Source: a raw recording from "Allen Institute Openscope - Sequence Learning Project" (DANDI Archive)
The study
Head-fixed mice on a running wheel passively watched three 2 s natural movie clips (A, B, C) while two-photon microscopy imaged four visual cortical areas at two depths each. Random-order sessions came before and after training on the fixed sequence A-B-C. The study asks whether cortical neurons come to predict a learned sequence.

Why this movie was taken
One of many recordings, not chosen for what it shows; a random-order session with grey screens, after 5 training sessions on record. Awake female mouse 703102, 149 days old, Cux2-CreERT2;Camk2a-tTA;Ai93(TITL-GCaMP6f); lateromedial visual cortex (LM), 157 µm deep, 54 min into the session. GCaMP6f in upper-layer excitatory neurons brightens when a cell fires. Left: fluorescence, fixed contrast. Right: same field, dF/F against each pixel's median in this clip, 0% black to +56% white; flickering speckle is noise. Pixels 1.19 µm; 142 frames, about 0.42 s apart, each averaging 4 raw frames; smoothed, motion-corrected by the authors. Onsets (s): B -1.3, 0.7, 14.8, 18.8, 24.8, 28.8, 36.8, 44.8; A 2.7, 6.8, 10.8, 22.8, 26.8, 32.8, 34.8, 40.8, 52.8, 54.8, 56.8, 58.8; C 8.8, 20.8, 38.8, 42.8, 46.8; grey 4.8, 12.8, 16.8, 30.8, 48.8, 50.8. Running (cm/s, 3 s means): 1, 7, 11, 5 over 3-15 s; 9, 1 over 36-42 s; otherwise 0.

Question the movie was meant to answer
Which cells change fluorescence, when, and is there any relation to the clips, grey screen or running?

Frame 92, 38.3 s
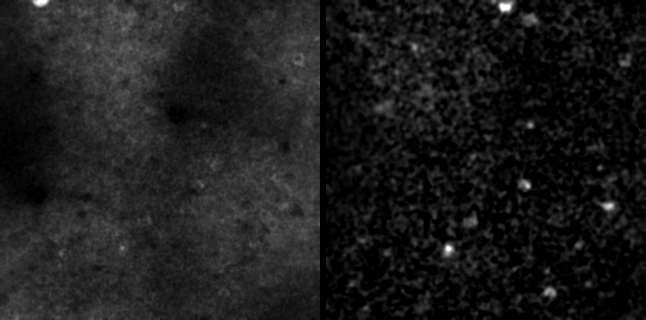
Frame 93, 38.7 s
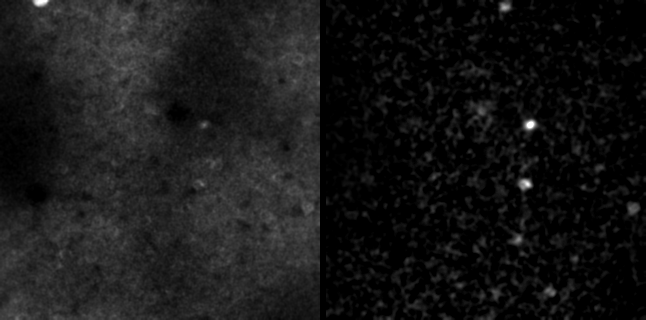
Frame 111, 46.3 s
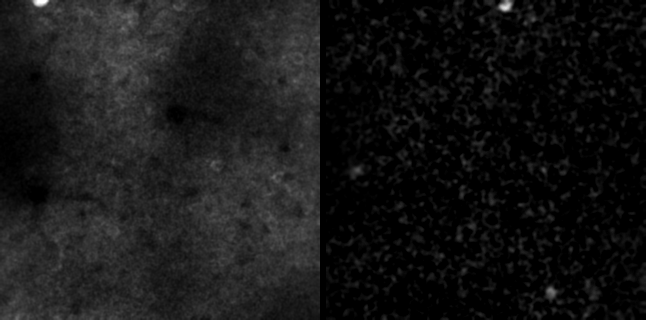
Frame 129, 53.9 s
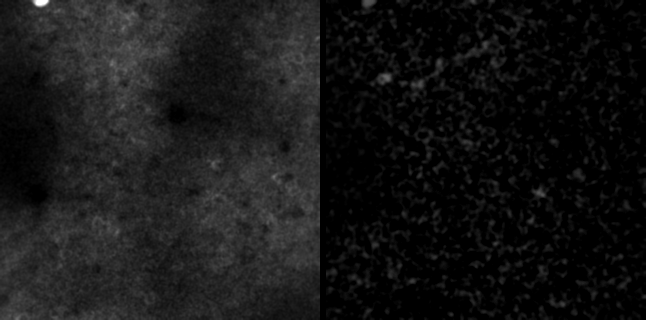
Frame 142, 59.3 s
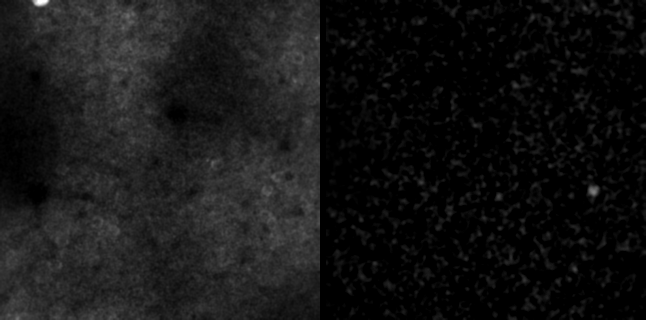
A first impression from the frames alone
A high-baseline neuron rises in grey, with a long burst that fills its dendrites. The soma starts to rise about 0.8 s into grey, lights a wide dendritic arbor by 50.1-50.5 s and stays up for seconds, unlike the brief clip-driven responses. The notes place its smaller rises late in two other greys (6.7 and 32.8 s), and none began within a clip. Candidates are release from pattern-driven suppression, coupling to slow arousal changes, or atypical physiology or sensor load. Several greys gave little or nothing, so grey alone does not trigger it.

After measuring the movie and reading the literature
A neuron that fires when the movies stop
One unusually bright neuron in a mouse's visual cortex stayed almost quiet during movie clips but brightened in 9 of 12 two-second grey screens, counted over recordings from two consecutive days.

What is missing comes first: pupil, luminance, eye position and a pre-training recording of this cell were not available, so the cause of the grey response is untested. What can be tested is its timing.

Many neurons in this field flash briefly. The brightest one, cut by the top edge, is nearly silent in clips and brightens in grey. At 48.8 s the screen turns grey; the soma reaches 33% dF/F at 0.84 s and then exceeds the 56% display ceiling, and thin dendrites are bright for two frames. Because they fade within about a second while the soma decays with a time constant near 1.3 s, the long plateau need not mean seconds of firing.

Vessel landmarks place the same cell in both other recordings of this mouse. The day before, it rose in 5 of 6 greys, twice with dendrites, while the mouse never ran. Over both sessions it rose in 9 of 12 greys and 6 of 50 clips; rises over 10% number 7 of 12 against 0 of 50. Permutation gives p = 0.0007 for this clip and 0.00005 for the day before, which is independent of how the cell was chosen.

Results against this: with a strict 0-2 s window the counts are 9 of 12 and 8 of 50, and shifted 0.2 s early they are 8 of 12 and 11 of 50 with p near 0.045 in each session. Two large steps lie in the frame at the next clip's onset, so clip onset may add to them. Three greys gave no scorable rise; two followed an earlier grey by 4 s, but another such grey did evoke one. The grey-free session has no event, which is expected of a cell with no large clip responses and is weak evidence.

Averaging blurs onsets by up to 0.4 s, and display clipping hides peaks and any suppression. None of these can create events locked to grey or light one cell's dendrites; field brightness is flat.

The best reading is a stimulus-off neuron; release from suppression is inferred, since suppression was not seen. Running is not needed; arousal, luminance or learned surprise remain open. A coarse screen found few comparable sites in two other mice, so the claim is for this cell only.

The kind is known. Spike recordings describe stimulus-off clusters in mouse visual areas, pyramidal cells included, one ramping to the next stimulus (PMC12094227). What is left is one identified upper-layer LM cell under 2 s movies on two days, with dendrites visible. The record does not report it and no paper was found.

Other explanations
1. Running: not needed (0 cm/s for the whole previous-day clip and at 48.8 s here), though the 4.8 s event here coincides with a run. Arousal or pupil: not testable. As a source independent of grey about 5%; as a contributor about 20%.
2. Luminance or OFF response to clip offset: steepest rises at +0.5 to +2.0 s argue against a simple short-latency response, but clip and grey luminance are not in the record. About 15%.
3. Clip onset after grey: the largest steps at 30.8 s here (34%) and 54.8 s the previous day (60%) fall at +2.0 s, in a frame that may include clip onset; the shifted-window test weakens the grey count. Rises had begun in grey both times, and the 4.8 s (this clip), 22.8, 48.8 and 58.8 s events rose before the next clip. Not the sole cause (about 7%); probably adds to some peaks.
4. Surprise or omission signal from training: grey is an ordinary random item; no pre-training recording of the cell was available. About 7%.
5. Overloaded or unhealthy cell: high baseline and slow decay after the two clipped bursts (tau 1.3 and 1.6 s) fit; several smaller events fall by about half in one frame. Could explain brightness and decay, not timing.
6. Artefact: projection is none (single plane); averaging 4 raw frames blurs onset by up to 0.4 s and cannot create an event; the per-clip median baseline and display clipping flatten the peak and hide dips; a 59 s excerpt limits the count to 6 greys. Light leak or motion would not light this cell's dendrites alone. Below 2%.
7. Chance or choice of one among about 50 cells: below 2%, given the previous-day repeat.

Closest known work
Nearest: PMC12094227 (opened; Diversity of omission responses, Sci Adv 2025). Spike recordings in mice viewing flashed images; two STIM-OFF clusters are suppressed by images and active in grey inter-stimulus intervals and omissions; cluster 5 ramps through the interval and peaks at next stimulus onset. They include pyramidal cells, occur in all visual areas, more in higher ones, are not image-selective and fire more in spontaneous epochs. Same: active in grey, delayed rise that can peak near the next onset. Differs: spikes not calcium; 0.25 s images in a rewarded task, not 2 s passive movies; clusters, not one cell over days; more common in deeper layers, ours at 157 um. Left as new: one identified upper-layer LM cell doing this under movies on two consecutive days, with dendrites visible.
PMC11787536 (opened): calcium imaging of image omissions in V1 and LM; excitatory cells overall do not respond to omissions except at the middle depth of LM; VIP cells do. The passages read show no such single cell.
PMC12953763 (search result only): omitted-sound responses in auditory cortex.
Suppressed-by-contrast cells in mouse visual cortex: recalled, not tested; PMC3040721 and PMC6948932 could not be opened.

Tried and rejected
Left-panel trace for amplitude: rejected, saturated. First cell screen counted the saturated soma many times; replaced by a de-duplicated screen, where site y13 x89 appears to be this cell's own dendrite. In that screen this cell was not the sole high scorer: y284 x12 here (0.91 of rise in grey, but 2 of 6 greys) and y7 x283 the previous day (0.93, 2 of 6) score as high on fewer events. Neighbour decay ratios are biased to noise and narrow peaks; no decay comparison is claimed. The grey-free session as strong evidence: withdrawn, since rises over 10% are 0 of 50 in clips anyway; the same display does show many other active sites there (66 local peaks over 20%). Circular shift p = 0.007 is only the smallest value 142 shifts allow.

